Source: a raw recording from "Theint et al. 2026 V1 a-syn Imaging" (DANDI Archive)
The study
Thy1-jRGECO1a mice were injected in primary visual cortex (V1) with alpha-synuclein pre-formed fibrils, which seed aggregates like those of Lewy body dementias, or with a control solution, and imaged awake through a cranial window over the following months. It asks how cortical alpha-synuclein pathology affects spontaneous and visually evoked neuronal activity.

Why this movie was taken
It is one of many recordings, made to compare activity across mice, times and conditions; nobody chose it for what it shows. Mouse 408, awake and head-fixed before a black screen, 5 months after injection (fibrils or control not stated), V1 upper layers, 200 µm deep. jRGECO1a brightens when neurons and their processes fire; it does not report aggregates. Left: fluorescence. Right: same field, rise above each pixel's 30th percentile in this clip, 0% (black) to +60% (white), smoothed; faint flickering grain is photon noise. Pixels 1.1 µm, about 410 µm across each panel. Raw rate 10 Hz, 4 frames averaged: one frame per 0.4 s, 59.6 s taken from about 5 min. Sideways motion was corrected rigidly; motion in depth and bleaching were not. No stimulus. Brief events are blurred by averaging.

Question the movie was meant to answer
Which cells or processes, if any, change in brightness without visual stimulation, where, when and how strongly?

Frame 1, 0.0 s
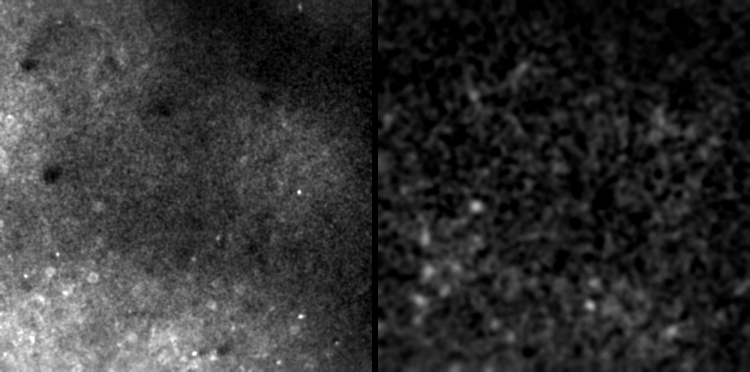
This is the upper cortex of awake mouse V1, probably layer 2/3, where excitatory pyramidal neurons sit in a dense neuropil of dendrites and axons. Action potentials open voltage-gated calcium channels. Calcium then binds jRGECO1a and brightens it, and the signal fades over hundreds of milliseconds as calcium is cleared, so somatic flashes report recent firing, most reliably bursts. Without a stimulus, firing comes from recurrent cortical input, thalamic drive and behavioural state. The recording asks how much such activity persists five months after injection; one clip of unstated treatment cannot show a fibril effect.

A few soma-sized spots stand moderately above baseline: an isolated one, a loose group in the brighter tissue below and to its side, and another farther across. Several coincide with rounded cell bodies in the fluorescence view, so they are probably neurons that have just fired, though one frame cannot exclude depth motion or early bleaching. Some ring-shaped somata, with indicator around a dim nucleus, show no clear rise. The neuropil is not silent: it stands about 6% above its resting level over the whole field, so many axons and dendrites probably carry calcium too. Small, very bright puncta stay near baseline, perhaps indicator held in lysosomes, as is known for this line [PMC6181368], or lipofuscin. Round dark gaps are probably vessels, and the dim corner may lie beneath a surface vessel.

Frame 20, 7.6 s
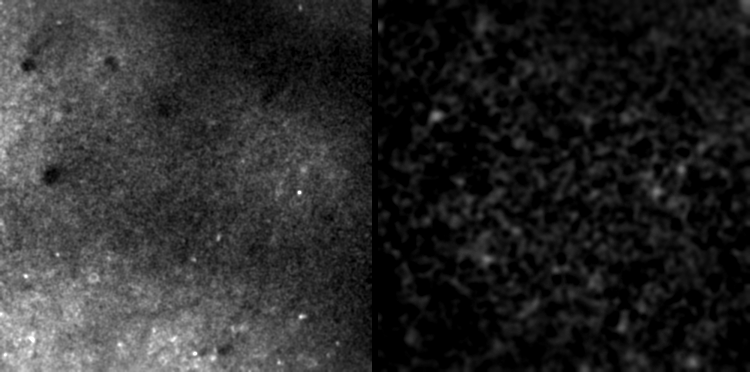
Individual neurons are firing one after another, but on top of three rises in neuropil calcium that span the whole field. The opening signals faded within 0.4 s while the compact puncta stayed steady. That fits calcium transients, whose jRGECO1a signal halves in under 0.2 s in anaesthetised mice of these lines [PMC6181368], rather than bleaching or a focus shift. At 1.2 to 1.6 s one cell at the far margin of the brighter tissue roughly doubled its fluorescence in a ring of cytoplasm around its dim nucleus, and it was at rest by 2.0 s. At 2.4 s two somata on the opposite side reached the top of the scale, probably reflecting bursts.

Other neurons fired for longer. A neighbour of the far-margin cell stayed raised from 2.4 to 4.4 s, a soma in the brighter tissue from 2.0 to 3.6 s, and one near the opposite margin from 4.0 to 5.2 s. Signals outlasting the indicator's decay this far imply repeated firing. Another soma flashed at 1.2, 3.6 and 6.8 s, saturating the scale the last two times, and one against the large vessel saturated at 4.8 s.

Neuropil rose by about 10% at 3.2 to 3.6 s and again at 4.4 s, and by 9% at 6.8 s, each time with half a dozen or more active somata. Shared input or a change in arousal could recruit axons and dendrites this broadly. Activity is now low again.

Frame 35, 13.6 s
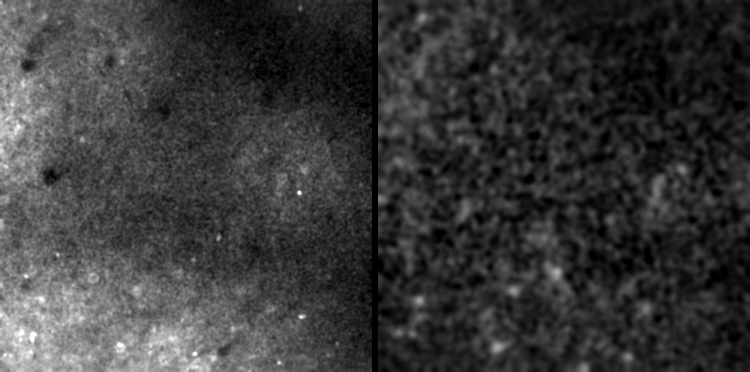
The network alternates between scattered firing and field-wide rises, with near silence between. At 8.8 s at least half a dozen somata in and beside the brighter tissue rose together over a faint neuropil increase, among them a compact source at the tissue's edge that had been firing since 8.4 s. By 9.6 s these had faded apart from a neuron at the tissue's far corner. At 10.0 s a pair beside a small vessel fired strongly as neuropil rose 6%; by 10.4 s the neuropil had fallen and a close neighbour of the corner neuron had joined in. At 11.2 s a ring-shaped neuron at the edge of the brighter tissue flashed to the top of the scale during another 6% rise. The field was nearly silent at 11.6 s, and at 12.4 to 12.8 s one marginal neuron reached the top of the scale without recruiting visible partners.

Now neuropil has risen about 10% everywhere, by nearly as large a fraction in the dim corner, which looks spared mainly because the display damps dim tissue. Several somata stand out, most of them not those seen at 8.8 s. Calcium is probably entering many dendrites and axons, through shared input or an arousal change. Puncta and vessels hold their contrast, so refocusing explains little of it.

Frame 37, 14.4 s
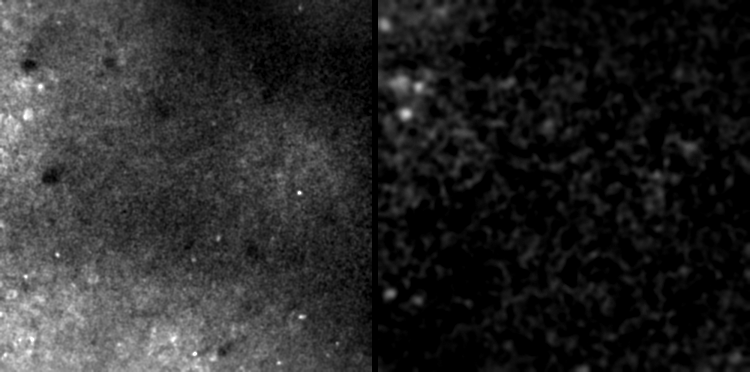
Shared activity is giving way to a local cluster of firing. At 14.0 s the field-wide neuropil rise was still about two-thirds of its peak, highest around three somata along the margin near the small vessels, which rose sharply, the middle one to the top of the scale. Now the neuropil is nearly back to rest, the lowest soma is quiet, the middle one is fading, the upper one persists, and a close neighbour stands out beside it. Their staggered timing suggests separate bursts, perhaps loosely linked by local recurrent input or a shared afferent. The neuropil around them stays faintly raised, consistent with local calcium entry into dendrites and axons.

Far below this group, one soma brightens modestly beside another still weakly elevated since 13.6 s. Most other tissue is at or below baseline. The lowest soma showed a clear ring of cytoplasm only while it fired; the vessels and puncta near it did not change, so it lost calcium rather than leaving the focal plane.

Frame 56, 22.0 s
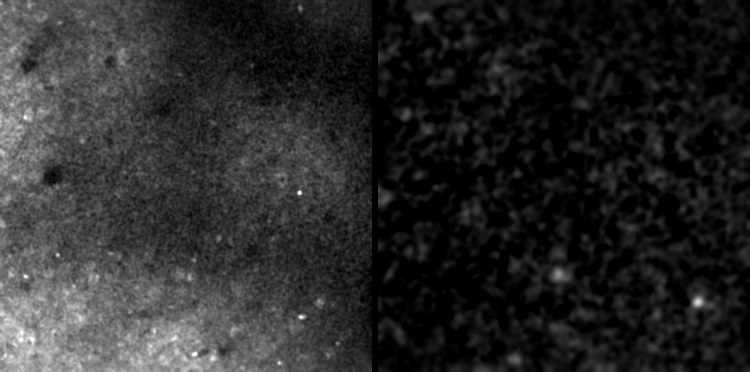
The network has passed through further brief shared rises and returned to sparse firing. At 14.8 to 15.2 s neighbouring somata in the near corner of the brighter tissue fired strongly while the rest of the field was quiet, and at 16.8 s scattered different somata were elevated. Neuropil rose about 7% across the field at 18.0 to 18.4 s, when about ten soma-sized spots stood out, the strongest being two neighbours beside a small upper vessel. It had ended by 18.8 s. A smaller rise followed at 20.4 s, and 21.2 s was nearly silent. Shared input or a change in arousal could explain such brief recruitment.

Now a neuron near the lower far margin is bright, with a weaker soma toward the brighter tissue.

One compact source, about 7 µm across, fired again and again: at 15.6 to 16.0, 18.0, 19.6 to 20.4 and weakly at 21.6 s. Two fixed puncta within about 50 µm of it stayed in place and did not pulse with it, so these are repeated calcium transients rather than focus changes. Its size suggests a soma caught off-centre or a thick dendrite.

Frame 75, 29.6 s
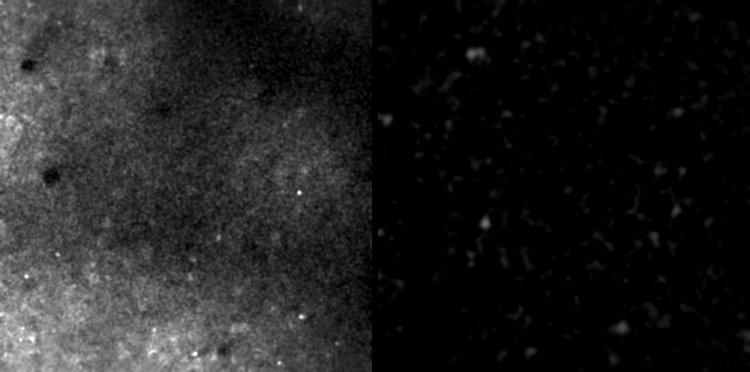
The network has again passed from near silence through shared recruitment and back. At 23.2 s almost every neuron was quiet except one in the patch with the bright punctum. The compact source that fired repeatedly in the last interval then became active again from 23.6 s, reaching the top of the scale at 24.4 to 24.8 s. Neuropil rose about 5 to 7% and stayed up from 24.8 to 26.4 s, far longer than the indicator's own decay, while a changing set of widely spaced somata fired. It fell below rest at 26.8 s. At 27.2 to 27.6 s a second rise brought strong firing in different neurons, including one near the far edge and another in the brighter tissue below.

By 28.4 s the neuropil had fallen. At 28.8 s a soma near that edge cell, not the same one, reached the top of the scale, and the compact source fired with it over a small neuropil rise. Both are now quiet, and only weak signal persists beside the small upper vessel. The changing cast suggests shared drive nudging different neurons past threshold, while a few cells are recruited repeatedly. Puncta and vessels kept their contrast, so the present dip is a real pause.

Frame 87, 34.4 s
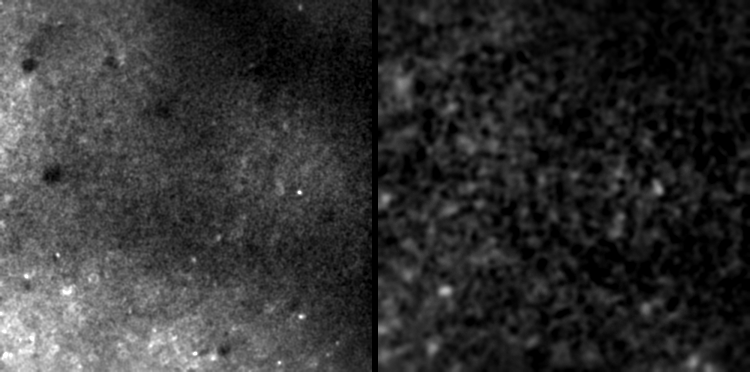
The neurons have spent this interval mostly quiet between two modest shared rises. At 30.4 s activity began in the lower bright tissue, where one soma rose clearly and a neighbour weakly; by 30.8 s neuropil was up about 5% over most of the field. By 31.2 s that area had dimmed while the opposite side stayed slightly raised and other somata lit up, so recruitment was uneven. From 31.6 to 33.6 s the neuropil stayed at or below rest, the longest lull so far, with only one neuron beside the large vessel moderately bright at 32.0 s.

Now neuropil is up about 6% across most of the field, with separate somata standing out, including one beside an isolated bright punctum. The strongest was already firing at 34.0 s, before the neuropil rose, and lies where a weaker rise occurred at 30.4 s, probably the same neuron joining both moments, so the cast is not wholly new each time. A ring-shaped cell about 30 µm away shows no clear rise, which argues for cell-specific calcium entry. Shared input or arousal remains a plausible driver.

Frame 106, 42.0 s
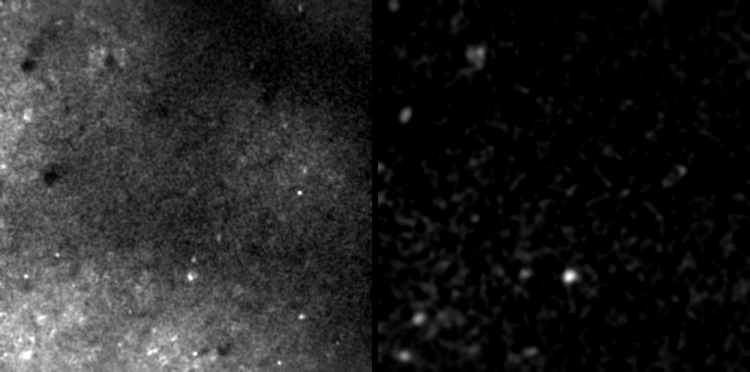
The neurons fired through several separate shared rises, then in a scattered burst in which somata briefly led the neuropil. By 35.6 s the neuropil had fallen. At 36.4 to 36.8 s it rose about 7% across the field while several widely spaced somata brightened, including one near the margin that was also raised at 34.4 s. It dropped by 37.2 s and returned at 38.0 s, this time unevenly: about 18% in the lower far corner against 5 to 9% elsewhere, and still 16% there at 38.4 s, when a largely different set of somata was bright. Such a patch suggests input reaching one part of the field more than the rest.

At 39.2 to 39.6 s the neuropil was near rest, yet up to about ten somata stood out, including an adjacent pair in the lower bright tissue. At 40.0 s neuropil rose 6% while two somata were still saturated, and by 40.8 s only a faint diffuse signal remained with few active cells. Neuropil also carries calcium in axons and in dendrites of out-of-plane cells, including layer 5 neurons, which express more strongly in these lines [PMC6181368], so it need not track local spiking.

Now the compact source at the edge of the lower tissue is strongly bright again, probably from a burst, with a weaker patch beside the small vessel.

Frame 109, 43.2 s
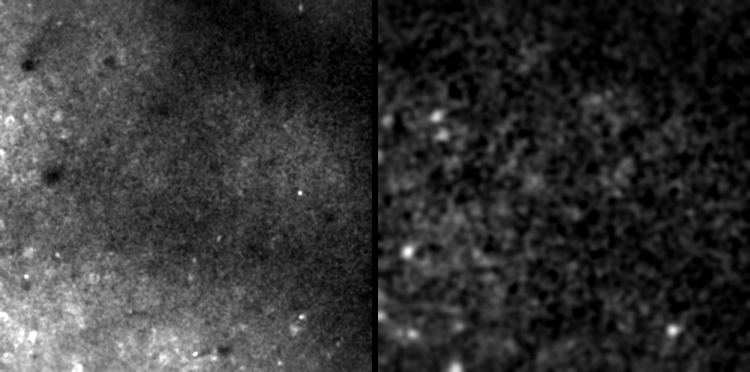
The neurons are moving from scattered firing into another shared rise, and individual cells enter in sequence. As the compact source of 42.0 s faded, a short row of somata in the lower bright tissue lit up at 42.4 s. The strongest was still raised at 42.8 s but has now dimmed. A neuron farther out, weak at 42.8 s, is now at or near the top of the scale. Two neighbours above the large vessel have been intermittently active since 42.4 s, and a soma beside an isolated punctum, faint at 42.8 s, has brightened sharply.

Meanwhile neuropil rose steadily over about a second, to 8% above rest. Local spiking was under way before the diffuse signal peaked, which fits recurrent recruitment, though shared input remains possible.

The isolated punctum beside the newly active soma and the gaps of the vessels stay as they were, so the rise reports calcium and not a change of focal plane.

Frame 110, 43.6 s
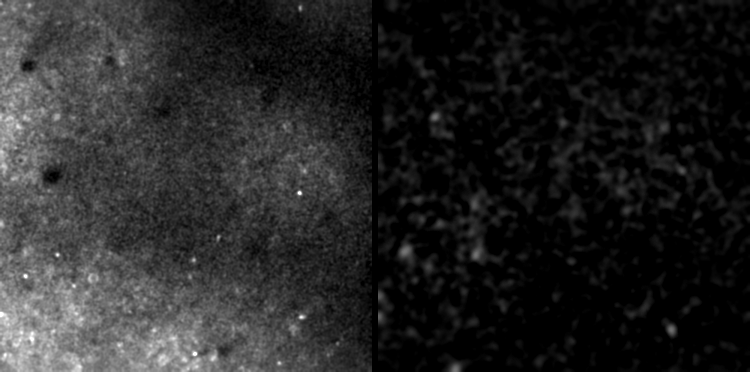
The shared rise ends almost at once: within 0.4 s the neuropil has dropped from 8% to its resting level across the field, and most of the active somata have dimmed with it. The neuron farther out that was near the top of the scale has lost more than half its signal, as has the soma by the isolated punctum. Of the pair above the large vessel, only the upper one stays weakly elevated. A faint soma-sized spot near the persistent ring-shaped cell was already raised at 43.2 s and now stands out because its surroundings fell.

jRGECO1a halves in under 0.2 s in anaesthetised mice of these lines [PMC6181368], so calcium clearance alone can produce a fall this fast if most of the contributing cells and processes stop firing together. That near-simultaneous stop suggests a shared drive was withdrawn rather than that local excitation ran down cell by cell. The vessels stay equally sharp, and the puncta look slightly crisper mainly because the tissue around them has dimmed.

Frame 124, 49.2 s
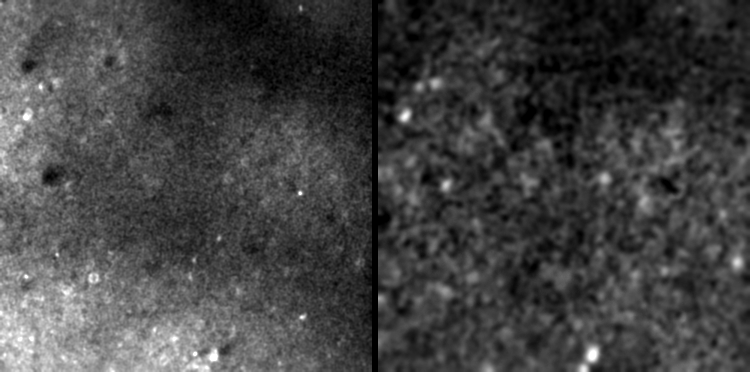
The neurons have fallen nearly silent and then been recruited into the strongest shared rise so far, with individual cells active before it. At 44.4 s the neuropil rose unevenly, about twice as much around the large vessel as in the upper tissue; at 45.6 s a scattered, different set of somata was raised. From 46.4 to 47.6 s the field was below its usual level. The compact source at the edge of the lower tissue fired into that silence, strongly at 46.8 s, and a marginal neuron above the large vessel rose weakly with it. By 48.4 s several neighbours beyond the compact source had joined it in a loose row.

Now that row has faded, except its farthest members. The marginal neuron, raised since 48.0 s, peaked at 48.8 s and is still strong, probably through repeated firing. A pair in the lower tissue is at or near the top of the scale.

Neuropil has climbed from 1% to 14% above rest in 1.2 s, reaching the dim corner too. Puncta and the large vessel keep their contrast, so dendrites and axons across the field are filling with calcium. Shared input or a change in arousal is the likeliest driver; behaviour is not recorded here.

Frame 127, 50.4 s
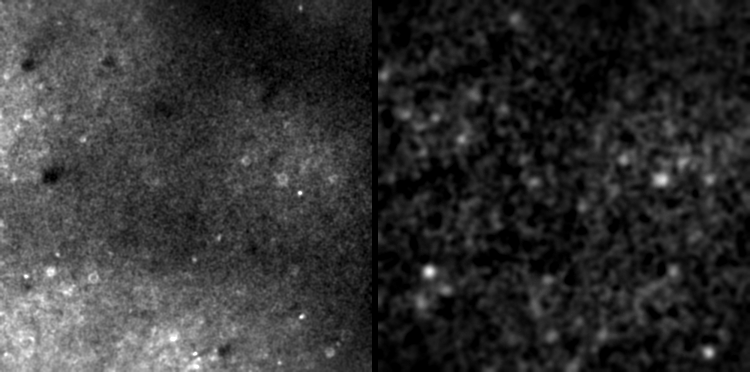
The shared rise has peaked and is subsiding while separate neurons fire through its tail. At 49.6 s neuropil stood about 19% above rest, the largest rise so far and highest toward the far side, and nearly twenty somata stood clear of it. It was still 10% up at 50.0 s and is 7% now, so it has lasted well over a second, longer than the indicator's own decay; input must have continued.

Of the lower-tissue pair, one was fading by 49.6 s while the other stayed bright. At 49.6 s the ring-shaped soma reached the top of the scale; it had lost most of its signal by 50.0 s, though its ring stayed visible throughout, so this was probably a brief burst. A neighbour also flashed at 49.6 s but faded over 0.8 s, suggesting longer firing. A cell about 35 µm from that neighbour is bright only now.

A soma near the isolated punctum peaked at 50.0 s and is still bright. The punctum beside it is unchanged, so its ring appeared because calcium brightened it. Another soma has newly brightened at the lower far margin.

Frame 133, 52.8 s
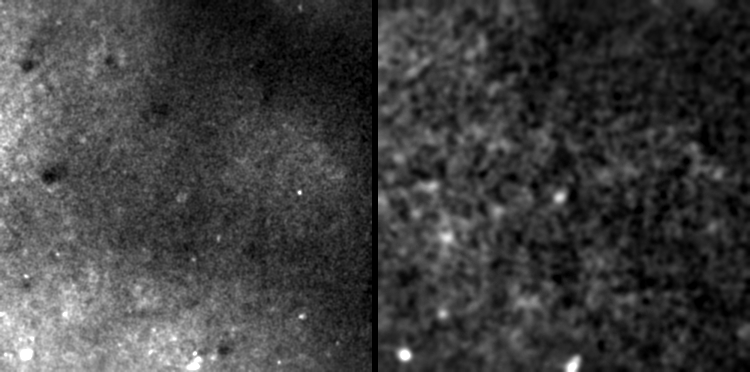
The neurons quietened, then fired again one after another into a new diffuse rise. By 50.8 s nearly all activity was gone. The lower-far-margin soma kept its faint ring as its signal vanished, which favours calcium decay there. At 51.6 s the ring-shaped neuron at the edge of the lower tissue flashed; its ring had stayed visible through the silence, so this was probably a burst. A neuron beyond the isolated punctum rose with it, peaked at 52.0 s and was fading by 52.4 s, when a marginal neuron above the large vessel flashed briefly.

An elongated source in the lower bright tissue, perhaps two touching somata or one with a thick dendrite, has saturated the scale since 52.4 s. The puncta and vessel beside it are unchanged, and its signal outlasts the indicator's decay, so the firing is probably sustained. Now a second lower soma saturates and a central one brightens.

The neuropil climbed in two steps, to 9% at 51.6 s and to 12% at 52.4 to 52.8 s, across the whole field. Several rings, including the 51.6 s cell's, are hard to see now; their calcium has decayed while the neuropil around them has brightened.

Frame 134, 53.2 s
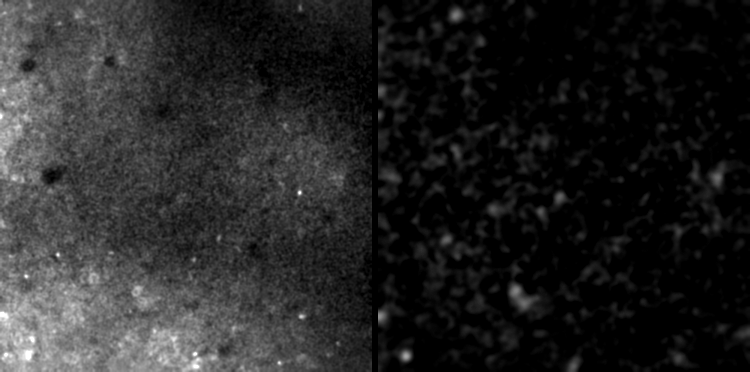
The diffuse rise collapses within 0.4 s, and many of the neurons lit at 52.8 s dim with it. Neuropil falls from 12% above rest to baseline everywhere, the elongated lower source and the central soma lose more than half their signal, and the second lower soma is still moderately bright. With an indicator that halves in under 0.2 s in anaesthetised mice of these lines [PMC6181368], this is what calcium clearance looks like when most firing stops together; vessels and puncta show no change of focus large enough to mimic it.

Not every cell stops. A ring-shaped soma in the lower tissue, about 50 µm from the ring-shaped neuron that flashed at 51.6 s, was moderately raised at 52.8 s and is just as bright now, so it kept firing while the neuropil fell. The 51.6 s neuron itself is back near rest with its ring still visible. Two other weak-to-moderate spots, one in the upper bright tissue and one near the far margin, may be separate neurons still active or newly firing.

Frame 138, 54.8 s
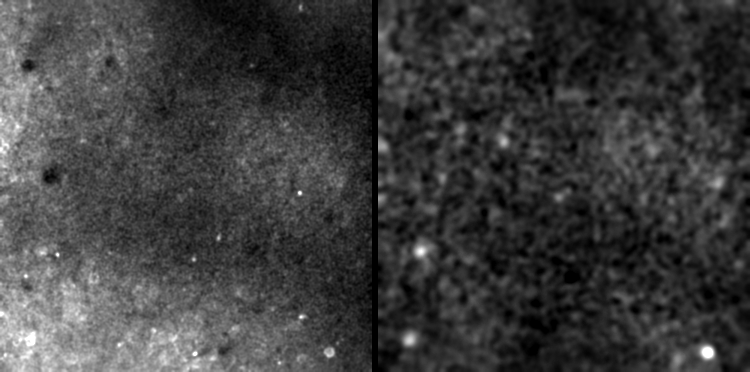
The neurons passed through near silence at 53.6 s, and then one cell fired before a new diffuse rise built. Beside the dim corner, a rounded soma reached the top of the scale at 54.0 s, stayed bright at 54.4 s and is gone now, as expected for a brief burst followed by calcium clearance. A loose diagonal row of weaker spots between the small vessels outlasted 54.0 s but has also faded.

Neuropil climbed over about 1.2 s, first in the upper bright tissue and now to about 12% above rest across the field, the dim corner included. Three other sources are bright: a ring-shaped neuron at the lower far margin and a soma at the edge of the lower tissue, both at the top of the scale, and one among bright puncta.

The marginal neuron was barely visible at 54.4 s and has since doubled its fluorescence. Three puncta around it look the same before and after, so it appears because calcium has entered it, probably during a strong burst, and not because it moved into focus.

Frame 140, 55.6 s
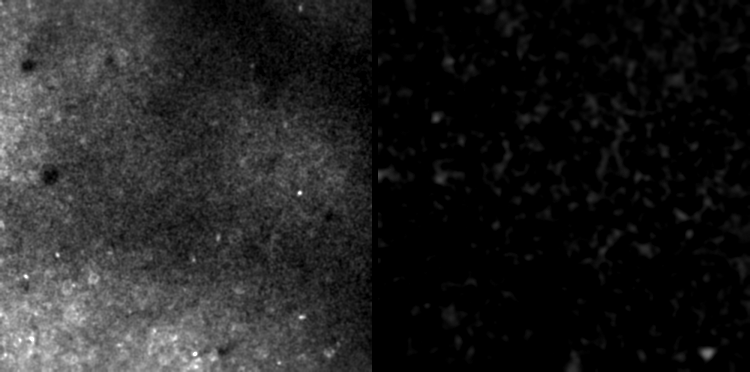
The neurons drop out of the diffuse rise in two steps and end almost silent. By 55.2 s the neuropil had fallen from 12% to 5% above rest, and the soma at the edge of the lower tissue and the one among bright puncta had largely faded. The ring-shaped neuron at the lower far margin stayed at the top of the scale with its ring still clear, so it outlasted the diffuse signal, probably through sustained firing. A neighbour about 30 µm away, already raised at 54.8 s, peaked at 55.2 s as its own ring lit up, so it fired slightly later.

Now the neuropil is at baseline, the neighbour's signal is gone and the marginal neuron is only weakly raised, its ring faint. The bright puncta around both cells are unchanged, so these losses can be read as calcium clearance after firing stopped. The remaining faint, thread-like patches are too weak to interpret as active dendrites.

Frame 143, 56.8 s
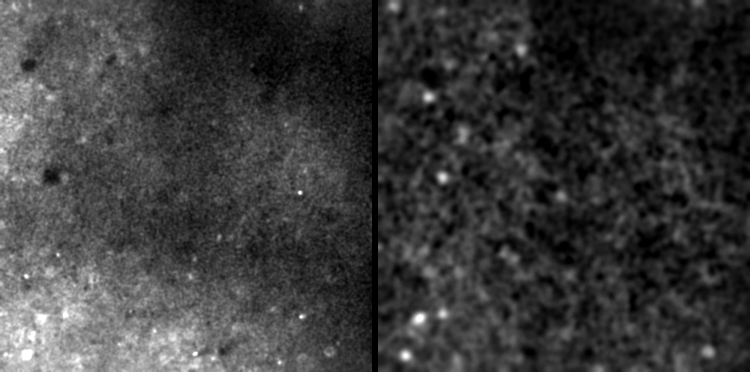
The neurons have left near silence and been recruited again, with single cells firing before a denser group. At 56.0 s a soma between the small upper vessels flashed and was gone by 56.4 s, probably a brief burst, and a spot against the large vessel began to signal. In the lower bright tissue, one neuron then became moderately bright while a second began to rise weakly. Now both are brighter, the second at the top of the scale, and so is a neighbour about 25 to 30 µm from the first. Filled, bright somata mark the second cell and this neighbour in the fluorescence view. Local recurrent excitation or shared input could explain this stepwise recruitment.

Neuropil has climbed from rest to about 10% since 55.6 s, with little difference in the dim corner once its low baseline is allowed for. The lower-far-margin neuron has brightened moderately again; its neighbouring puncta are steady, so renewed firing is the likeliest cause. The spot against the large vessel has persisted and strengthened, so it is probably a neuron too, since the vessel's outline has not moved.

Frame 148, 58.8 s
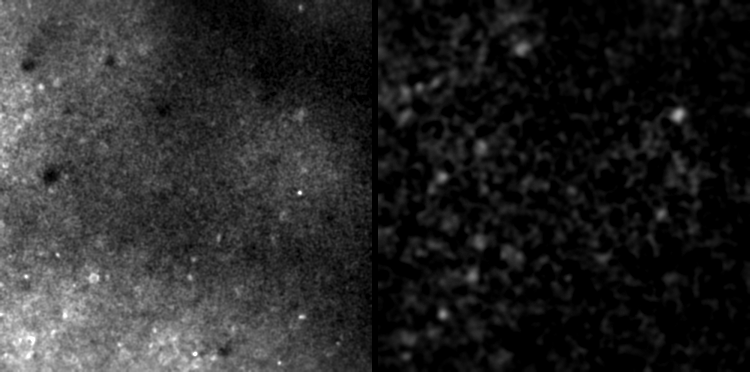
The neurons shift from the cluster in the lower bright tissue to wide recruitment, then to near silence. Neuropil stayed 9 to 11% above rest from 56.8 to 58.0 s, so the drive was prolonged. The neighbour that topped the scale at 56.8 s faded first, while the second cell stayed bright through 57.6 s, when the first cell peaked. At 58.0 s the second cell was fading and the first had dipped, and at least ten other soma-sized spots stood out. One saturated in the lower tissue, another above the large vessel, and a pair sat against that vessel, one of them active since 56.0 s. Most had dimmed by 58.4 s, when neuropil was still 8% up; it has fallen to near rest now.

The saturated lower neuron is the ring-shaped cell that outlasted the collapse at 53.2 s, so it has joined two shared rises. It climbed over 0.8 s and was almost quiet 0.4 s after its peak, as a burst would be. The first cell was raised again at 58.4 s, which suggests that its firing paused and resumed.

Now one soma in the far bright tissue is newly raised. The other ring-shaped cell is sharply outlined yet only weakly elevated, showing that a visible ring alone need not mean a strong burst.

